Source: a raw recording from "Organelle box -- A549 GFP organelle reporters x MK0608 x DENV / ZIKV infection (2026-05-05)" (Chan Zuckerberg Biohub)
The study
Live A549 human lung adenocarcinoma cells carrying one GFP organelle marker and one mCherry virus reporter were filmed with or without dengue or Zika virus, in DMSO (vehicle) or MK-0608, an inhibitor of viral genome replication. With this marker, 16 fields each were filmed for uninfected DMSO, uninfected MK-0608 (30 µM) and Zika with DMSO.

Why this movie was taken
It is one uninfected, DMSO-only field (well F2), a control for the drug and Zika wells. Top left: GFP-TOMM20 (mitochondrial outer membrane), maximum projection that may miss part of the cell depth. Top right: label-free phase, one plane. Bottom left: mCherry pAL17, a Zika translocation sensor; from general knowledge, such sensors are anchored in the endoplasmic reticulum and enter the nucleus when cut by viral protease. Bottom right: merge, GFP green, mCherry magenta. Four frames, at 0, 6, 12 and 18 h after the first; 0.353 µm per pixel. Fluorescence is reduced in size, at fixed contrast with gamma 0.7; bright parts can saturate. Bleaching, drift and focus are uncorrected. Cells can move, divide or detach unseen between frames; fields may overlap. Not chosen for any event.

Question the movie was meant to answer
Without virus or drug, what do the cells, their mitochondria and the sensor signal look like over 18 h, and does anything change?

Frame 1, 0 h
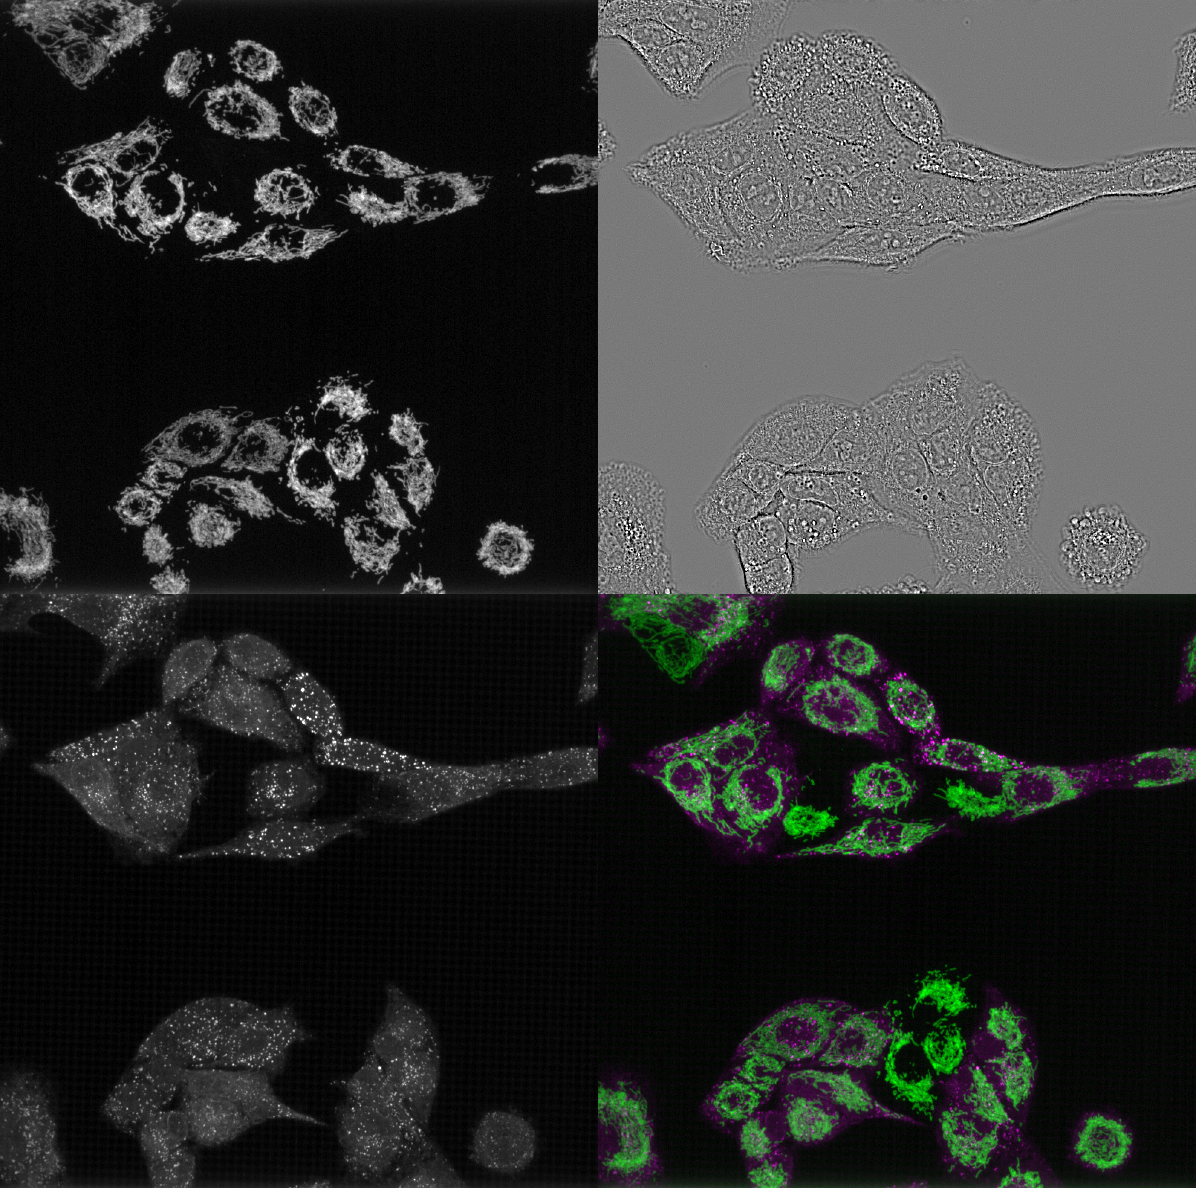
A549 cells, an epithelial line from lung adenocarcinoma, grow here as cohesive islands with open substrate between them. Their mitochondria, outlined by GFP-TOMM20, a receptor of the outer-membrane import complex, normally fuse, divide and travel along microtubules. The pAL17 sensor should stay tethered to the endoplasmic reticulum until viral protease releases its mCherry part to the nucleus. With neither virus nor drug, this field tests how much growth, movement and mitochondrial or sensor change occurs anyway.

The cells look healthy and well spread at the start, covering about half the field. Phase shows flattened cells pressed together, a tapering chain of several elongated cells extending from the upper island, a thin lamella reaching that island from the cells beyond its top edge, and one isolated, granular, compact cell that still keeps a ring of mitochondria. Most mitochondria form dense tubular networks around dark nuclei, with thinner filaments and short pieces toward the periphery, so there is no general fragmentation or collapse.

Sensor level varies: several cells with bright TOMM20 in both islands have almost no mCherry, probably because they lost or never expressed the construct. Elsewhere it is diffuse with many bright puncta, and no nucleus clearly stands out above its cytoplasm, as expected without protease. The puncta may be sensor aggregates or mCherry in lysosomes, where it is known to stay fluorescent (PMC3931630); without a lysosome or ER marker, this frame cannot tell.

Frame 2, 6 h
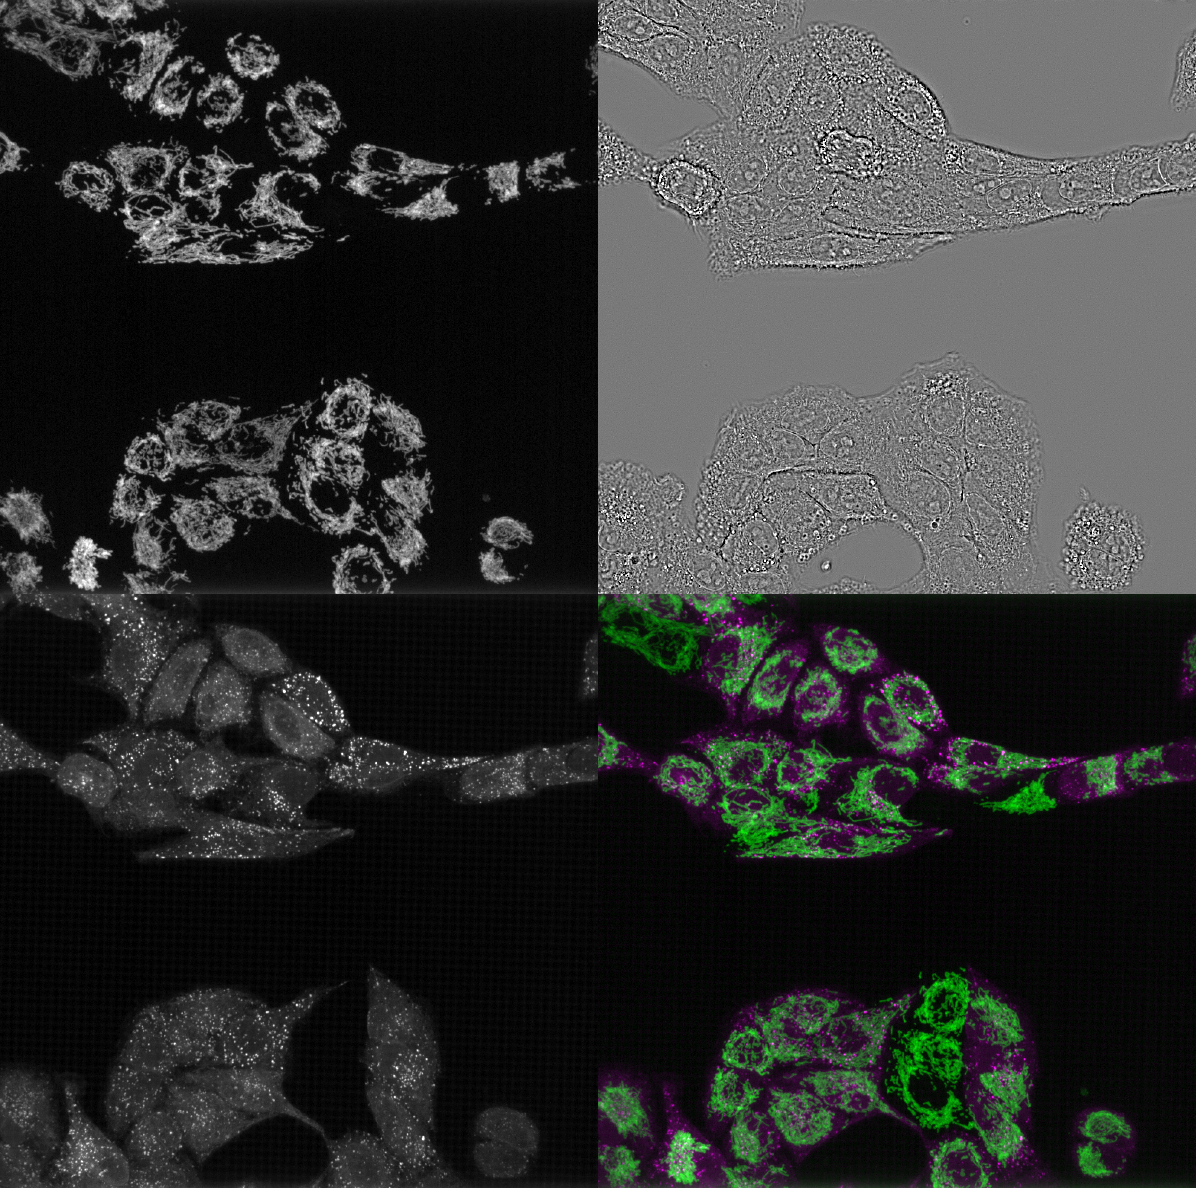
The uninfected cells keep dividing, rearranging and joining. The isolated granular cell now holds two separate mitochondrial masses, and a cleft splits its sensor signal, so it most likely divided between frames and its daughters remain together. The upper island, reached at 0 h only by a thin lamella, is now broadly joined to the cells beyond its top edge. The lower island has met the neighbours along its flank, where a newly seen cell has densely clumped mitochondria and crowded sensor puncta. Cells cover about 53% of the field, up from 48%; division and migration could both contribute, and six-hour gaps prevent tracing every cell.

Mitochondria mostly remain networked around nuclei. In the elongated cell along the upper island's lower edge they run in parallel filaments, probably following aligned microtubules. A rounded, refractile cell at that island's edge has strong sensor signal, a ring of mitochondria and no clear nucleoli, so it is probably in or near mitosis. A second rounded body lies within a patch that already lacked both labels at 0 h. Its missing TOMM20 is therefore best explained by non-expression; it too may be mitotic, although a dying cell remains possible.

The low-sensor group in the lower island persists, favouring stable loss or silencing of the construct over a brief fluctuation. Elsewhere puncta remain, and no nucleus clearly gains mCherry.

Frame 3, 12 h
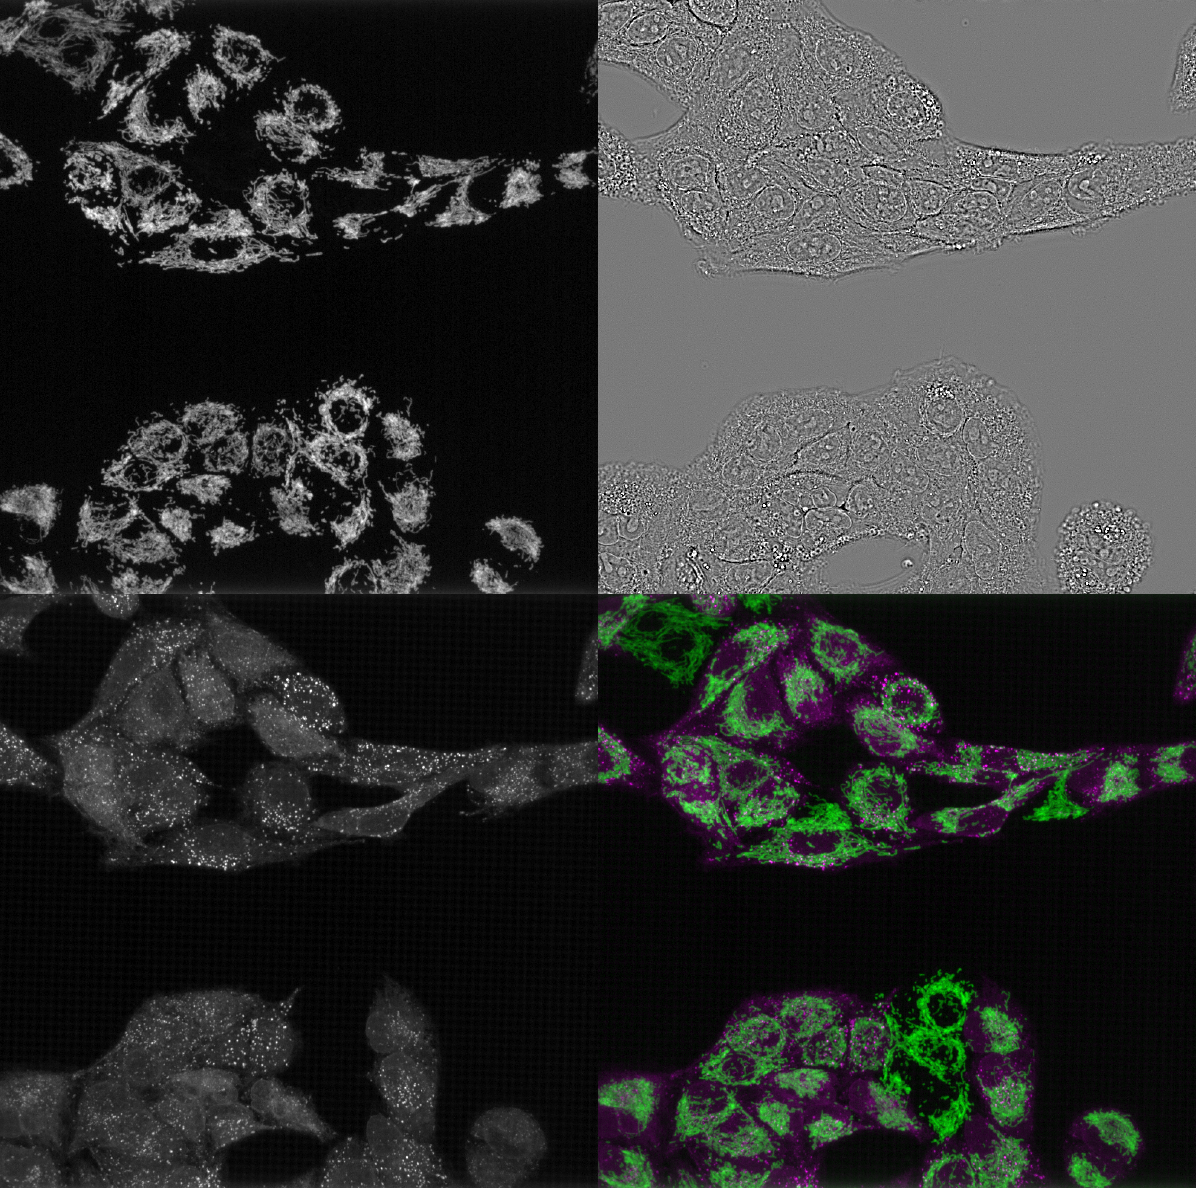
The uninfected cells keep proliferating and repacking, now covering about 57% of the field. The lower island holds more, smaller cells with compact mitochondrial networks where broader cells lay, so some have probably divided, and the last notch between it and the neighbours it had met by 6 h is nearly filled. Where the refractile cell stood at the upper island's edge, two flattened nuclei now lie side by side in cytoplasm with the same unusually strong sensor signal. They are most likely its daughters, respread after mitosis, though the division itself fell between frames.

The second refractile body is also gone. Flat cells with intact nuclei occupy that area, and part of it still has almost no TOMM20 or sensor signal. This fits a label-negative cell that rounded and respread, although a dead remnant could have detached.

The isolated cell still shows two mitochondrial masses within one round outline, and a cleft still separates two sensor territories, which favours two daughters over one binucleate cell. Networks elsewhere stay tubular. The low-sensor column persists, supporting a stable expression difference, and no nucleus clearly gains mCherry.

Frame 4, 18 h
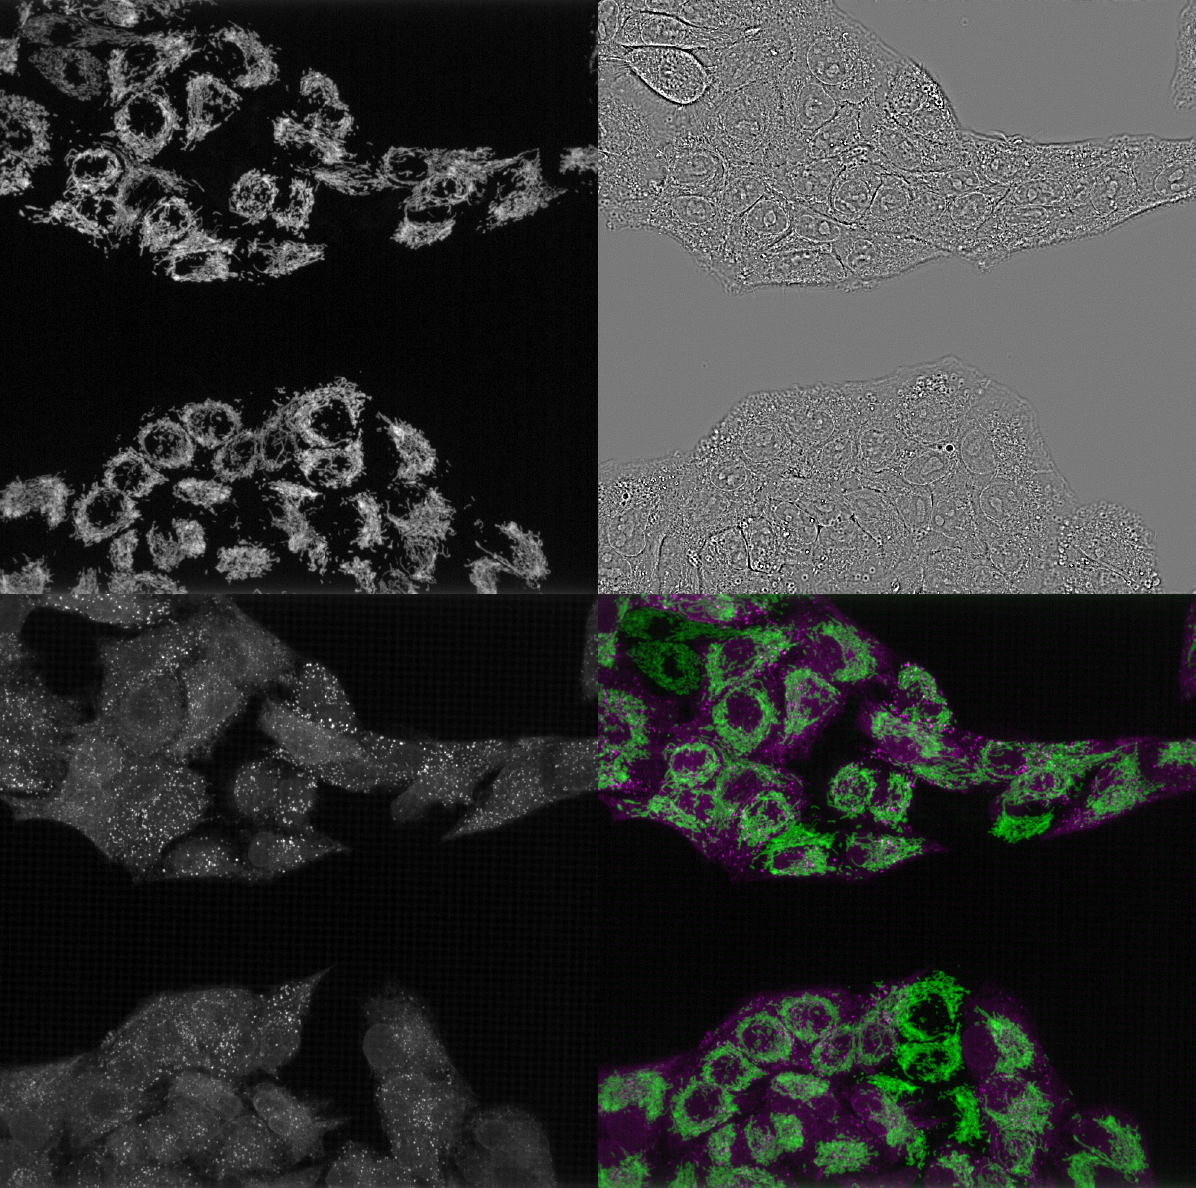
The uninfected cells keep dividing, spreading and closing gaps, now covering about 62% of the field. In the upper island, the round cell with one mitochondrial ring is replaced by two touching cells with neighbouring nuclei, and the elongated cell along the lower edge by two compact ones. Both were most likely divisions, with each pair inheriting TOMM20-labelled mitochondria and punctate sensor.

The isolated granular pair has flattened and joined the lower island, so it was viable. A straight border now runs between its two mitochondrial masses, further favouring two daughters over one binucleate cell. Gaps in both islands have filled. At the upper one, a refractile oval cell with dim TOMM20 and no sensor lies where flat cells of the same labelling lay before; its mitochondria look shorter and more granular than their long filaments. It may be rounding for mitosis, when mitochondria are known to fragment (PMC8595210), or be loosely attached.

Mitochondria elsewhere stay tubular around nuclei, and the low-sensor column persists, supporting heritable loss or silencing. Some nuclei carry smooth mCherry, as at earlier times, at levels that resemble their own cytoplasm rather than clearly exceeding it. Without virus, this is probably background or cell thickness, a baseline for judging Zika wells.

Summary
Uninfected A549 cells kept growing as cohesive islands for 18 h, their cover rising from about 48% to 62% of the field. At 0 h the cells were spread, with tubular TOMM20-labelled mitochondria around their nuclei, while the pAL17 sensor was diffuse and punctate at levels that differed between cells. By 6 h the upper island was broadly joined to cells beyond its top edge, the lower island had met the neighbours along its flank, the isolated cell contained two mitochondrial masses, and two cells in the upper island had rounded. By 12 h one rounded cell had been replaced by two neighbouring nuclei with the same strong sensor signal, and the lower island held more, smaller cells. By 18 h another upper-island cell and the elongated lower-edge cell had each been replaced by an adjoining pair, most likely daughters, while the remaining gaps had filled and the isolated pair had joined the lower island. Mitochondria shifted with cell shape but mostly stayed networked. No chromosome marker or separating pair confirms a division in progress, so proliferation is inferred from rounding, probable daughter pairs and more numerous cells; migration may also contribute. Without viral protease the sensor should remain ER-tethered, and no nucleus clearly became enriched.

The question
The movie answers partly. Without virus or drug, the cells change chiefly in number, packing and contact, visible by comparing 0 with 18 h, with intermediate steps at 6 and 12 h. All four frames show tubular perinuclear mitochondria without general fragmentation or collapse. The sensor remains variable, diffuse and punctate; smooth mCherry over some nuclei resembles the level of their cytoplasm. In two Zika fields of the same experiment, by contrast, many nuclei fill with smooth mCherry well above their cytoplasm by 12 to 18 h, so the absence of that change here is informative. Live imaging of a related ER-anchored reporter likewise found no nuclear rise in mock-infected cells (PMC9640912). Six-hour gaps hide mitochondrial dynamics, mitosis and many cell fates. The projection and display limit fine measurements, and one field cannot represent all controls.

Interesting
1. Some cells have bright TOMM20 but little sensor; others in the upper island have nuclei in phase but almost neither label. The low-sensor column persists for 18 h. This suggests stable loss or silencing, fairly likely, and such cells could not report infection. Sorting and regrowing them, with construct PCR and mCherry staining, would test it.

2. A cell at the upper island's outer edge carries large, bright sensor puncta from 0 to 12 h, while neighbours are more diffuse; similar puncta remain there at 18 h. The difference is clear, its cause uncertain: aggregates or lysosomal mCherry. Co-imaging LAMP1 and an ER marker, with lysosomal inhibition, could distinguish them.

3. The lower island's outward-facing tip moves only about 2 µm in 18 h, while the concave notch beside it advances roughly 8 µm and the inner gap fills. Edge shape may influence where cells advance: in other epithelia, concave edges close by purse-string-like movement and convex edges by crawling (PMC12527913). Crowding could also explain it, and one island is only suggestive. Frequent imaging of patterned islands, with myosin or proliferation inhibited, would test it.

